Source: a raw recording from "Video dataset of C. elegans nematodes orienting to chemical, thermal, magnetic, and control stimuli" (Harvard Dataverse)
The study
The authors film groups of wild-type (N2) day-1 adult C. elegans in chemical, thermal or magnetic gradients or fields, or in control conditions, and track animal centroids to compare migration strategies.

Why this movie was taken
It is experiment 8 of the no-field control for magnetotaxis, one of many repeat assays; coils cancel the Earth's magnetic field in the arena. Nominally 20-30 worms are placed in a droplet at the centre of a 10 cm agar square and can crawl away only once it is absorbed, at an unrecorded time. Single greyscale USB-microscope view without fluorescence; worms are small bright curves. Only the central ~36 mm is seen, roughly 56 µm/pixel (inferred; zoom may vary). There are 360 frames, 5 s apart, about 30 min (inferred from the preprint; no timestamps). Worms merge when clumped and may leave or re-enter the view; body undulations are not resolved. Background subtraction and dimming also fade worms that stay put for nearly the whole movie and leave dark halos around clumps. Fixed crosses, dark marks, rings or scratches are taken to be plate features, reflections or pen marks of unknown meaning. Assays were randomly rotated, so image directions have no known meaning.

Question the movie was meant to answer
With the magnetic field cancelled, when and how do worms move from the release point, and do their paths share any direction?

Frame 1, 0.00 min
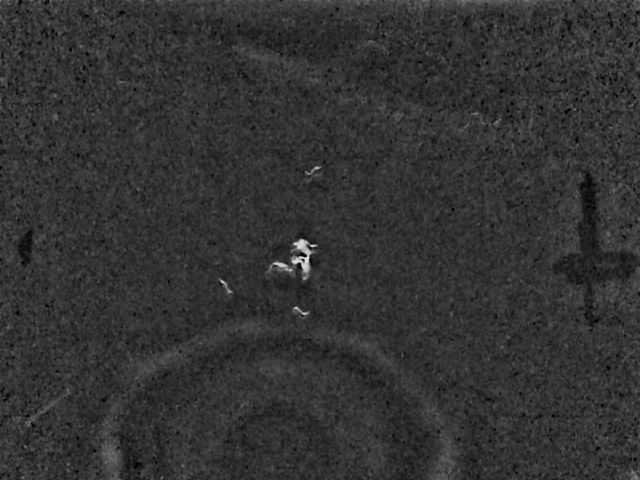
The system is a group of day-1 adult wild-type hermaphrodites, each about a millimetre long, released together on bare agar. A worm crawls by passing dorsoventral bends along its body: motor neurons contract the body-wall muscle on one side and, through GABA neurons, relax the other, while a thin water film presses the animal onto the agar so the bends give thrust. In other work, worms taken off food alternate forward runs with reversals and sharp turns, and sensory neurons such as AWC, ASI and AFD bias these to steer. AFD has also been proposed to sense magnetic fields, a disputed claim. With the field cancelled here, any shared heading would need another cause, such as plate cues, contact between worms or chance.

At the start, most visible worms are still massed at the presumed release point, where overlapping bodies form a branched clump that cannot be counted. Residual liquid probably holds them, because surface tension traps worms in a drop, though clumping itself could also do so. Three separate worms already lie roughly 3–5 mm out on different sides, bent in shallow S-shapes typical of crawling. Dispersal has therefore probably begun for a few, with no common direction evident, but one frame cannot show their movement or heading.

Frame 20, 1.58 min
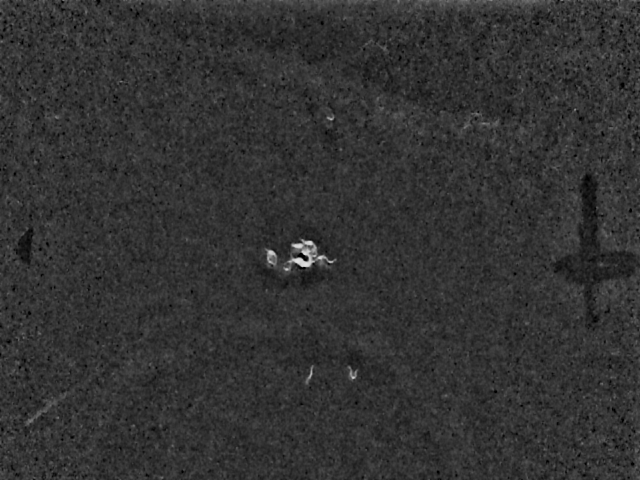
Dispersal is a trickle: single worms break free while the rest stay held together. One new animal leaves the clump at about 1.1 min and heads the same way as a worm already outside. Whichever of the two it became, it covered about 4 mm in 15 s, roughly 0.3 mm/s, a brisk forward run for an adult off food. The worm on the opposite side barely moved for half a minute, then crawled 3–4 mm farther out before bending sharply, perhaps starting a reorientation. The third outlier coiled by 0.08 min, straightened, and from about 0.3 min crawled some 2 mm straight back to the clump, meeting its near arm by 0.5 min. Lying outside thus does not mean a worm is committed to leaving, and its own crawling can bring it back.

The clumped worms keep changing shape without spreading much, so their muscles are working but their thrust is not carrying most of them away. Residual liquid remains the likely trap. The loop beside the clump could be a coiled worm or a small wet group. Two animals sharing a heading is too few to show a common direction.

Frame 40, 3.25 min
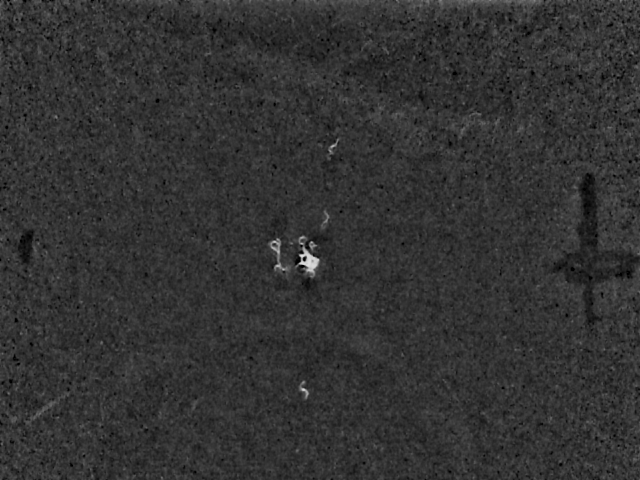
Worms outside the clump are turning often instead of holding a course, yet one has already gone far. One of the neighbouring pair ran sideways about 3 mm, doubled back, turned again and was last seen at 3.00 min at the edge of view, nearly 13 mm from the clump, so it probably left. Its partner went out about 2 mm and returned, with little net gain. The opposite outlier stayed almost in place until about 2.4 min, then drifted roughly 1.5 mm back toward the release point. These winding paths fit the local search known from worms recently taken off food, in which command interneurons such as AVA drive reversals that often lead into sharp turns, though reversals are not resolved here.

By 3 min another worm has worked free on the side opposite the departing animal, weakening the hint of a shared heading. The former loop briefly touched the clump, then became a looped strand nearly 2 mm long, so it probably now holds at least two worms. Curled bodies at the clump's margins keep changing shape; residual liquid, mutual contact or both may be holding them.

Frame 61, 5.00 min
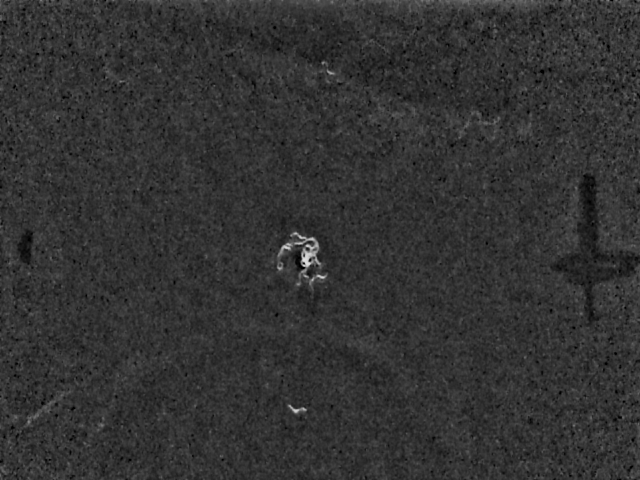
The clump is loosening but not yet dispersing. Until about 3.8 min the worms form a compact mass; from about 4.2 min single bodies can be made out, and by 5.00 min several reach outward on more than one side. Residual liquid is probably soaking into the agar, so the film binding the worms weakens and their bends gain traction. The side strand straightens into an arc around the clump by 4.4 min, then links with it. That curve might follow the edge of a shrinking wet patch, though the liquid is not visible.

The most recently freed worm goes out about 1.5 mm, comes back and appears to rejoin by 4.4 min, so contact or residual moisture can still recapture animals. The farther worm on its side runs about 3.5 mm in 20 s, then lingers, hooking its body. The remaining worm opposite curls tightly twice, probably in sharp reorientation turns, and nets only about 1 mm outward. Short runs broken by turning still fit local search, with no shared heading.

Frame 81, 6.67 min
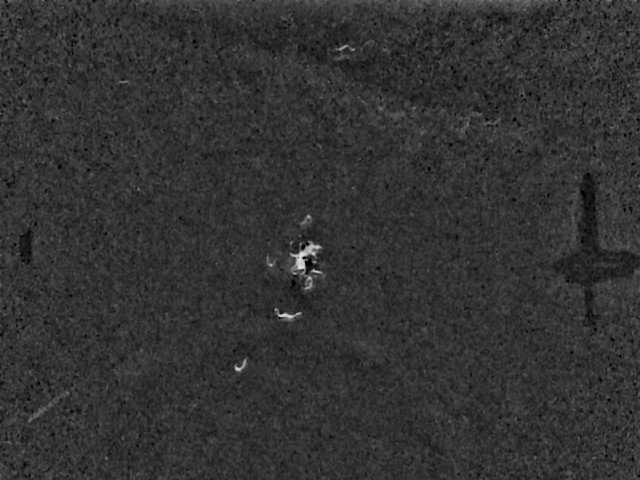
The clump is now shedding animals, although a tangled core persists. The arc that had wrapped around it has broken up by 5.25 min, leaving a curled body that stays separate about 2 mm away. From about 5.8 min, several other curled bodies show gaps from the core. A thinning water film is probably weakening the capillary forces between bodies, and individuals can pull apart. Still, those that remain curled close by gain little ground and may be turning, or held by leftover moisture.

Just beyond them, two worms move out together to about 3.5 mm from the core's centre, lying apart around 6.25 min and touching before and after, with bodies joined end to end by 6.67 min. Another looped worm emerges on the opposite side by 6.42 min. The far worm beyond the pair runs obliquely back about 4 mm by 6.08 min, then flexes nearly in place. Its counterpart across the plate shuttles back and forth about 11–12 mm out. Departures on opposite sides and frequent turning still argue against a shared heading.

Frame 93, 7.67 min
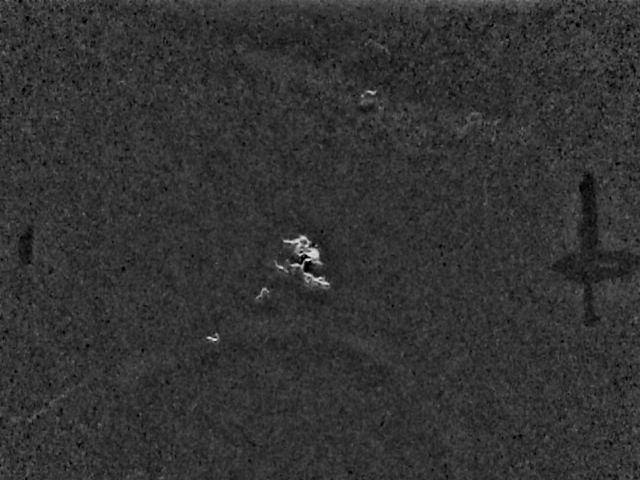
Escape from the clump has partly reversed: animals that came free are going back, so the last note's "shedding" was not yet net dispersal. The two worms lying end to end part by about 7.00 min. One then lingers, flexing in place. The other crawls around the core at roughly 0.1–0.2 mm/s, curves inward, and apparently merges with it by 7.67 min, when a new strand extends from that side. The loop opposite is reabsorbed by 6.83 min, and the curled animal beside the core drifts out slightly before returning to its margin.

Because these worms crawl back across open agar, their own turning brings them within reach, and contact or leftover moisture then probably holds them. Attraction to other worms is possible but untested here. The far worm beyond the pair travels about 2 mm sideways without getting farther from the release point, and its counterpart across the plate ends about 2 mm nearer. Such looping fits local search, with no shared outward heading.

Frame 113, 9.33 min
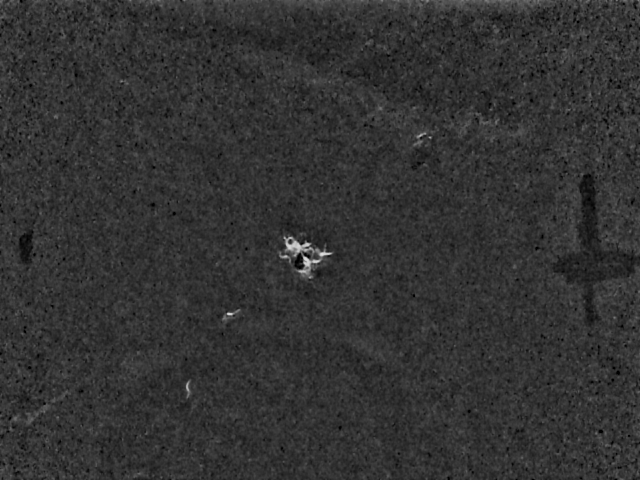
The clump is still recapturing animals as fast as it releases them. The curled worm at its margin is no longer separate by 8.25 min and has probably merged with the core. An animal pulls off one end at about 7.92 min, where a crawling worm had just docked, so it may be that worm after a contact of only some 15 s. It gets roughly 3 mm from the core's centre by 8.50 min, then curls back against the margin and can no longer be seen apart by 9.08 min. The core tightens into looped bodies, then from 8.75 min worms reach outward again on opposite sides, so they keep bending without breaking away. The dark core cannot be read as liquid, because background subtraction produces it.

Among the free worms, the pair member that lingered stays curled until about 8.5 min, then drifts outward. The far worm beyond it coils tightly at 7.92 min and, after a delay, runs about 3 mm outward, as might follow a reorientation turn. Its counterpart across the plate doubles back, runs sideways at about 0.17 mm/s, then slows, ending hardly nearer the core. Turning still dominates, with no shared heading.

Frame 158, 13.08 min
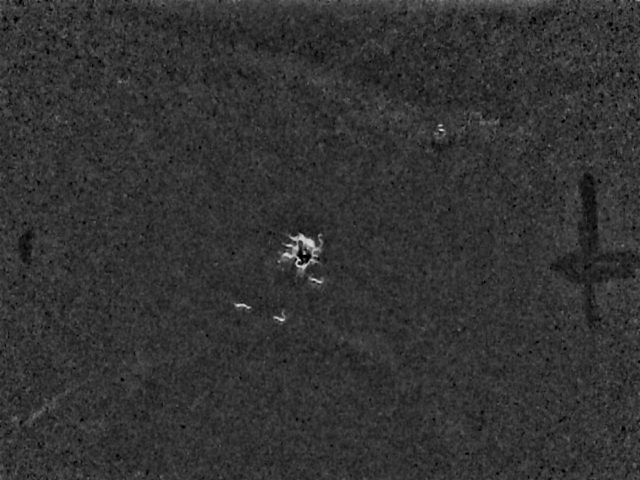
The clump still holds most animals, but by 13.08 min it is releasing worms singly again. At 10.00 min several curled bodies show gaps from it, yet by 11.17 min they have drawn back into a compact mass. From 11.83 min, body ends fringe the core on most sides, as if those worms can bend outward but stay held at their inner ends. Residual moisture or entanglement would both fit.

The lingering pair member crawls back and has probably joined the core by about 10.8 min. The far worm coils, stays nearly in place for over a minute, then comes back about 4 mm. A worm leaving the core at about 12.3 min meets it: the two touch from 12.58 min and have parted by 13.00 min. Contact on open agar therefore does not by itself hold worms together, which points to something local to the core, such as moisture or many-body entanglement. Another worm lies just clear of the margin by 13.08 min. The counterpart opposite loops out to 14 mm at 11.00 min, comes back to about 11 mm, then slows. Three free worms now share a side, but at least one got there by travelling inward, so this is not evidence of a shared outward heading.

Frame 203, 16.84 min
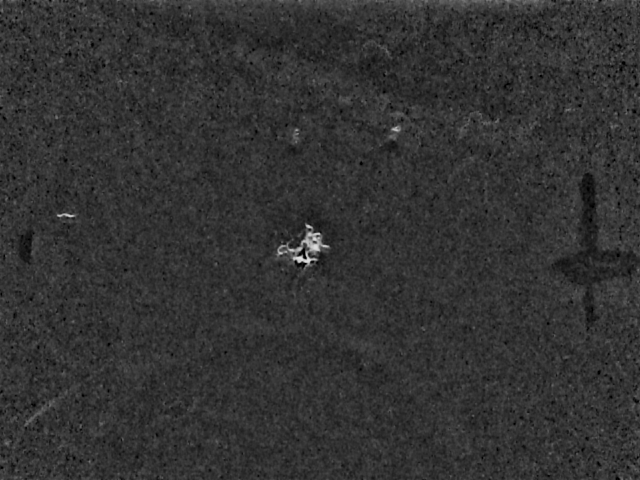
One worm now makes a sustained trip away from the release point. It curves out from about 4–5 mm to 13 mm from the core, fastest between 14.33 and 15.00 min (about 0.17 mm/s), assuming it is the same animal throughout. The trip is not unprecedented, since earlier animals also got 12–14 mm out, but the run itself is steadier. Worms turn less and range farther after about 15 min off food (PMC4358340), so this could be the start of that global search, but one track cannot show it and the time since food is unknown.

Two other worms near the core probably rejoin, one by 13.67 min and another, after curling beside the margin, by 15.59 min, so the release in the last note was again mostly temporary. A new animal then separates elsewhere and is probably the one nearly 7 mm out by 16.84 min. The long-standing opposite worm comes inward about 5 mm in 45 s, lingers, then drifts outward again, so sustained runs can point at the core as well as away from it. The core keeps changing shape but remains tangled, and departures still diverge.

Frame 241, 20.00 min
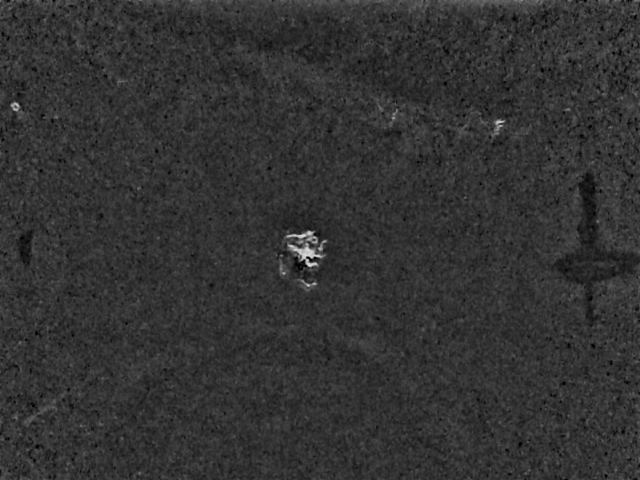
Sustained departure has spread to further animals. A worm breaks free at about 17.6 min, hesitates about 5 mm from the core with a bent body, then accelerates to roughly 0.17 mm/s and is 13 mm out by 19.50 min. The earlier long-distance worm, on the opposite side, turns off its line and travels to about 18 mm before coiling near the edge of view by 20.00 min. Both slow or bend after their runs, as expected when command interneurons interrupt forward crawling with turns.

Of the two worms between these tracks, one runs about 5 mm in 25 s, near 0.2 mm/s, toward the nearest edge and is last seen there at 19.09 min, about 13 mm from the core. The other stays within about 1 mm. They came close together around 18.42 min and may have swapped identities, but they parted within about half a minute. Longer runs fit a shift toward global search, while three animals heading to different edges show no shared direction.

The core still mostly holds its animals: two bodies reach out at 18.92 min and are back by 19.50 min, while a different margin has a worm just clear, about 2 mm from the core's centre, at 20.00 min, which could still rejoin.

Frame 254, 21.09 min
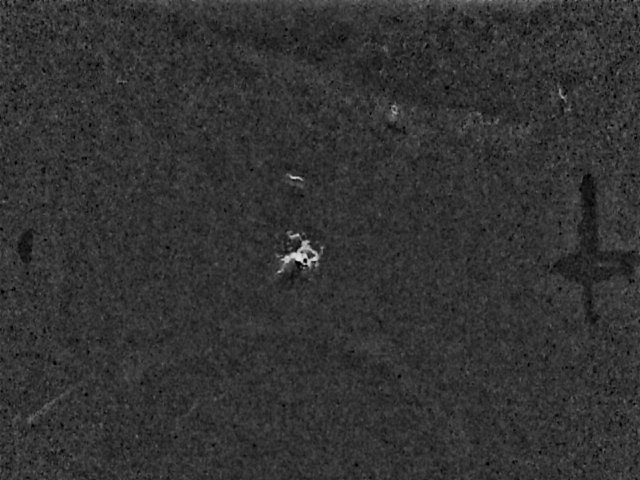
The runners away from the core are now breaking their runs with turns, while the core releases one worm and takes back others. The second long-distance animal crawls another 3 mm outward by 20.50 min, at about 0.1 mm/s, then coils and straightens across its old course by 21.09 min. That sequence fits a reorientation turn in which deep bending, probably recruited through RIV and SMD head motor neurons as other work suggests, resets the heading. The first long-distance worm uncoils, flickers in and out at the edge of view, and is gone by 20.92 min, so it probably left. The worm between them stays put and curls into a loop.

The animal lying clear of the core at 20.00 min is briefly joined by another body, but both are back by 20.50 min. From a different margin a new worm frees itself by 20.75 min, bends sharply, and turns sideways about 4 mm out. The three departures favour one half of the plate but fan widely, too few to show bias.

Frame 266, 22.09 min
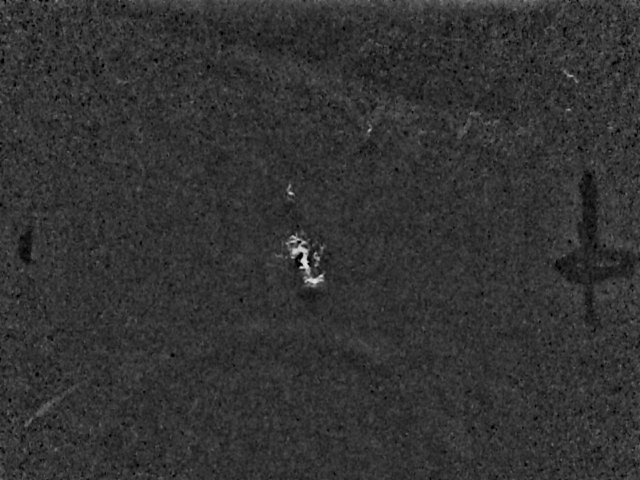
The dispersing worms are now reorienting rather than extending their range, and the core stretches without releasing anyone. The animal most recently freed alternates tight curls with straighter postures, staying almost in place until 21.92 min, then moves about 1 mm back toward the core. Repeated deep bends with no run between them fit bouts of turning, though a moist patch that spoils its traction could do the same.

The worm that had looped midway out uncoils by 21.25 min, crawls some 2–3 mm obliquely inward by 21.92 min, and bends back at 22.09 min. The farthest worm goes about 2 mm sideways, then doubles back at about 21.5 min and runs roughly 4 mm at 0.13 mm/s before swinging across again. The long outward run has therefore not continued.

On the opposite margin, bodies push out from 21.42 min, and two ends splay apart nearly 3 mm from the core's centre at 21.92 min. By 22.09 min they are bundled together again, still linked to the core, so bending there produces thrust that contact or residual moisture probably resists. No shared heading emerges.

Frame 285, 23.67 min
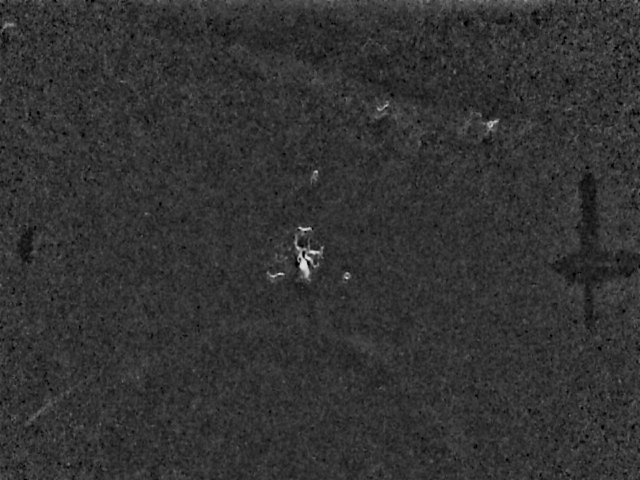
The core is releasing animals again: the bundle that had been splaying at its margin breaks up between 22.84 and 23.17 min, and one worm, probably from it, appears about 2.5 mm from the core's centre. A second animal pulls clear on another side by 23.67 min, and a third lies across the opposite margin, barely separated. A thinning moisture film or repeated tugging could free them, but earlier escapes were often reversed. The first soon stops gaining distance and coils into a tight ring by 23.67 min, probably a deep reorienting turn.

The farthest worm runs inward at about 0.12 mm/s until 22.84 min, then slows and bends, ending about 5 mm nearer the core. The midway animal flexes almost in place, while the one nearest the core shuttles between about 3 and 5 mm out. A worm newly visible at the far corner of the view may be an earlier leaver returning. Frequent turning and inward travel still show no common heading.

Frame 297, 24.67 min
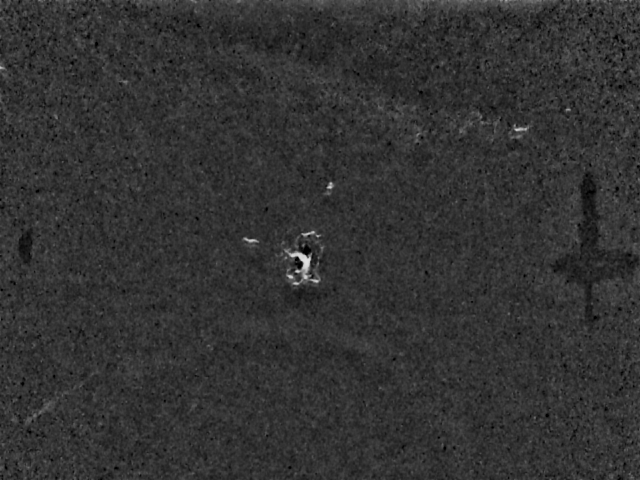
Release from the core is again partly undone. The ringed worm uncoils by 23.84 min and runs round the core's margin at about 0.17 mm/s, but is touching it by 24.17 min and can no longer be followed separately. Its run implies good traction, so its own curved path probably caused the recapture. The animal freed on the other side first skirts the core, then seems to turn back near 24.00 min and ends about 3 mm clear. A brief exchange of identities there cannot be excluded. Other bodies still curl at the core's edge, active but held.

The nearest free worm comes about 2 mm inward, turns back outward by 24.17 min, then flexes almost in place. Of the two far worms, one loops outward and back before fading into the background after 24.34 min; the other lingers, makes a quick outward dash of about 2 mm, then stalls. The corner animal curves back and is leaving the view. Frequent course changes still fit local search, with no shared heading.

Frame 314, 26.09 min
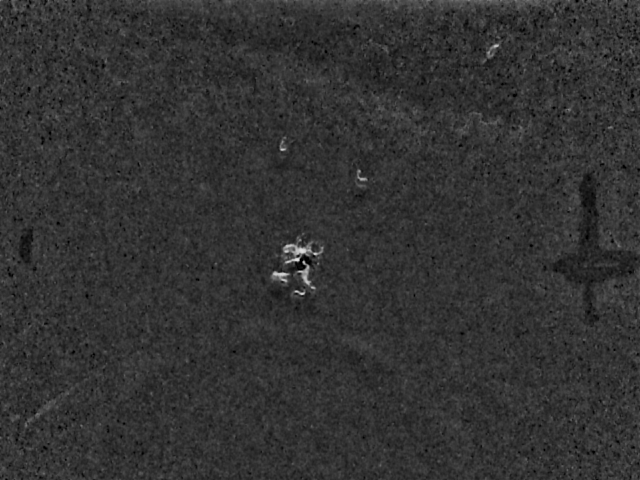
Free worms are now making sustained runs, but their curved paths keep them from spreading outward steadily. The far worm stays put until 24.92 min, then travels about 10 mm at 0.12–0.16 mm/s, reaching nearly 19 mm from the core before turning back to about 16 mm. Its path first bends gradually, as a bias in head bending would produce, then near its farthest point swings through well over 90° within about 20 s. No coil is resolved, but a turn that tight could also be a sharp reorientation between frames.

A second worm, probably the one lost from view earlier, runs inward, passes side by side within about a millimetre of the slow-moving animal near 25.34 min and continues at similar speed, then stalls and curls. Unless they swapped identities, proximity alone does not hold worms together, which makes moisture or entanglement a likelier trap at the core.

The animal previously 3 mm clear crawls back and merges by 25.17 min. The core then loosens: arms extend by 25.84 min, and by 26.09 min a paired body and an S-shaped worm lie just clear. Headings still differ.

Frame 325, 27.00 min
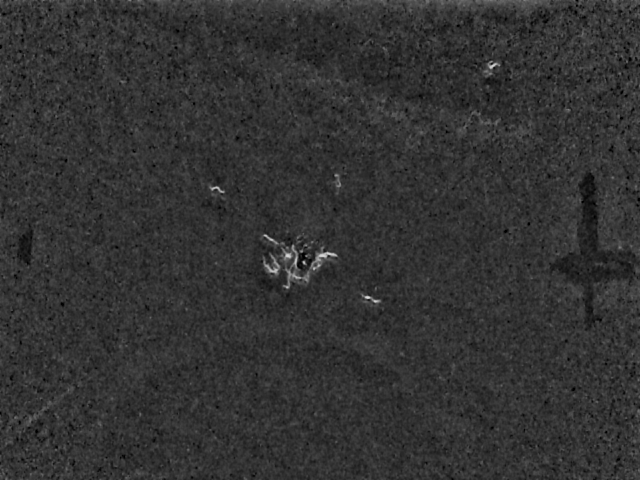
The core is opening while still holding most of its animals. By 27.00 min it has become a loose network of individually traceable bodies, with strands reaching out on two sides and a U-shaped group, probably two worms, just clear. This fits weakening capillary or contact forces, although earlier loosening was reversed.

One worm extends from the margin at 26.42 min, breaks free by 26.50 min and crawls about 3 mm in 30 s, reaching roughly 4.5 mm out. The earlier S-shaped escapee gets about 2 mm farther, curls near 26.42 min, and is back among the core's bodies by about 26.67 min.

Of the two mid-distance worms, one flexes slowly until 26.67 min, then runs about 3.4 mm sideways at 0.17 mm/s, ending no farther from the core. The other travels sideways, then doubles back after 26.67 min, possibly by reversing. The farthest comes in about 2 mm, returns partway and bends tightly. Search still dominates, and headings still diverge.

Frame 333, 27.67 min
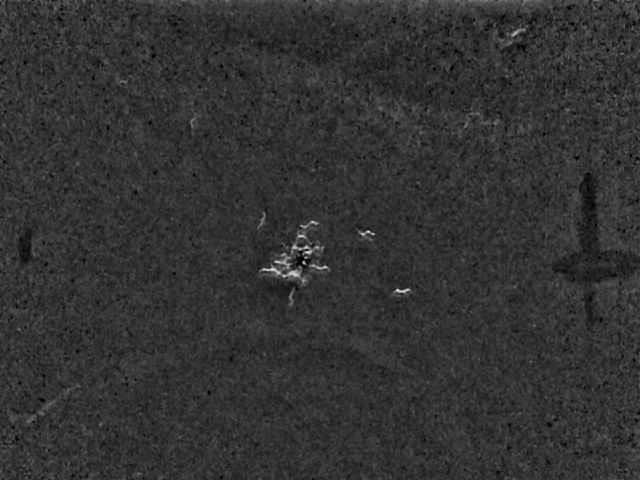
The core is now fraying on several sides at once, and bodies that were held at its margin are pulling out as separate crawling worms. The strand on one edge curls by 27.25 min, comes free by 27.34 min and slides a short way along the margin, then lingers there. A neighbouring body works loose and is about 3 mm from the core's centre by 27.67 min, when another lies just clear on the opposite side. The U-shaped group, by contrast, is drawn back among the others by 27.34 min. Weaker moisture or entanglement forces would let more bends become thrust, but these escapes are still reversible.

One mid-distance worm first moves sideways, then turns outward and goes from about 6 to nearly 10 mm at roughly 0.12 mm/s. The other heads toward the core, passes about 3 mm from its centre and veers around it, so a core-ward heading need not end in recapture. The recent escapee turns, then gains under 2 mm. The farthest worm hesitates, then moves out again from about 15 to beyond 17 mm. Headings still diverge.

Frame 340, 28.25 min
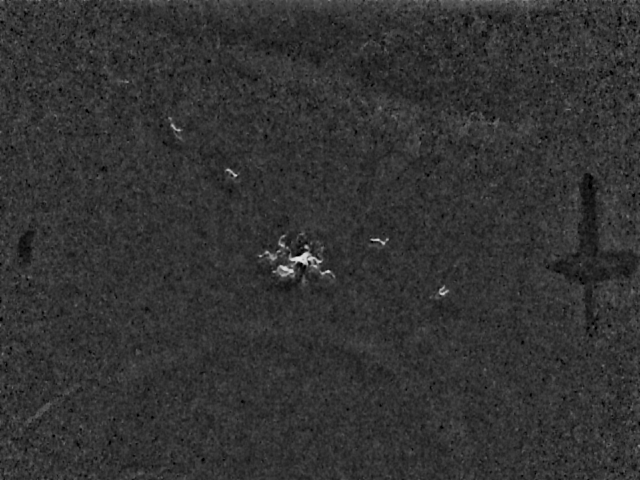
The core takes back some animals it was shedding, while one it did release travels well clear. The body lying clear on one side at 27.67 min shortens toward the margin and is absorbed by 28.00 min. The wavy body at another edge curls in by 27.84 min. But the neighbouring body that had worked loose, about 3 mm out at 27.67 min, keeps going to about 6 mm at roughly 0.13 mm/s, then stalls after 28.09 min, so the fraying did free at least one worm. From 28.09 min, bodies reach out once more on two sides, and by 28.25 min a looped group is barely separate. The muscles keep working, but contact or leftover moisture probably still holds these worms.

The worm that had veered around the core now flexes almost in place about 4 mm out. One on another side gains over 2 mm, then hooks and curls, as in a reorientation turn. The farthest accelerates outward and is gone by 28.00 min, having probably left the view. The others mostly flex or turn nearly in place. The outward runs diverge, giving no shared heading.

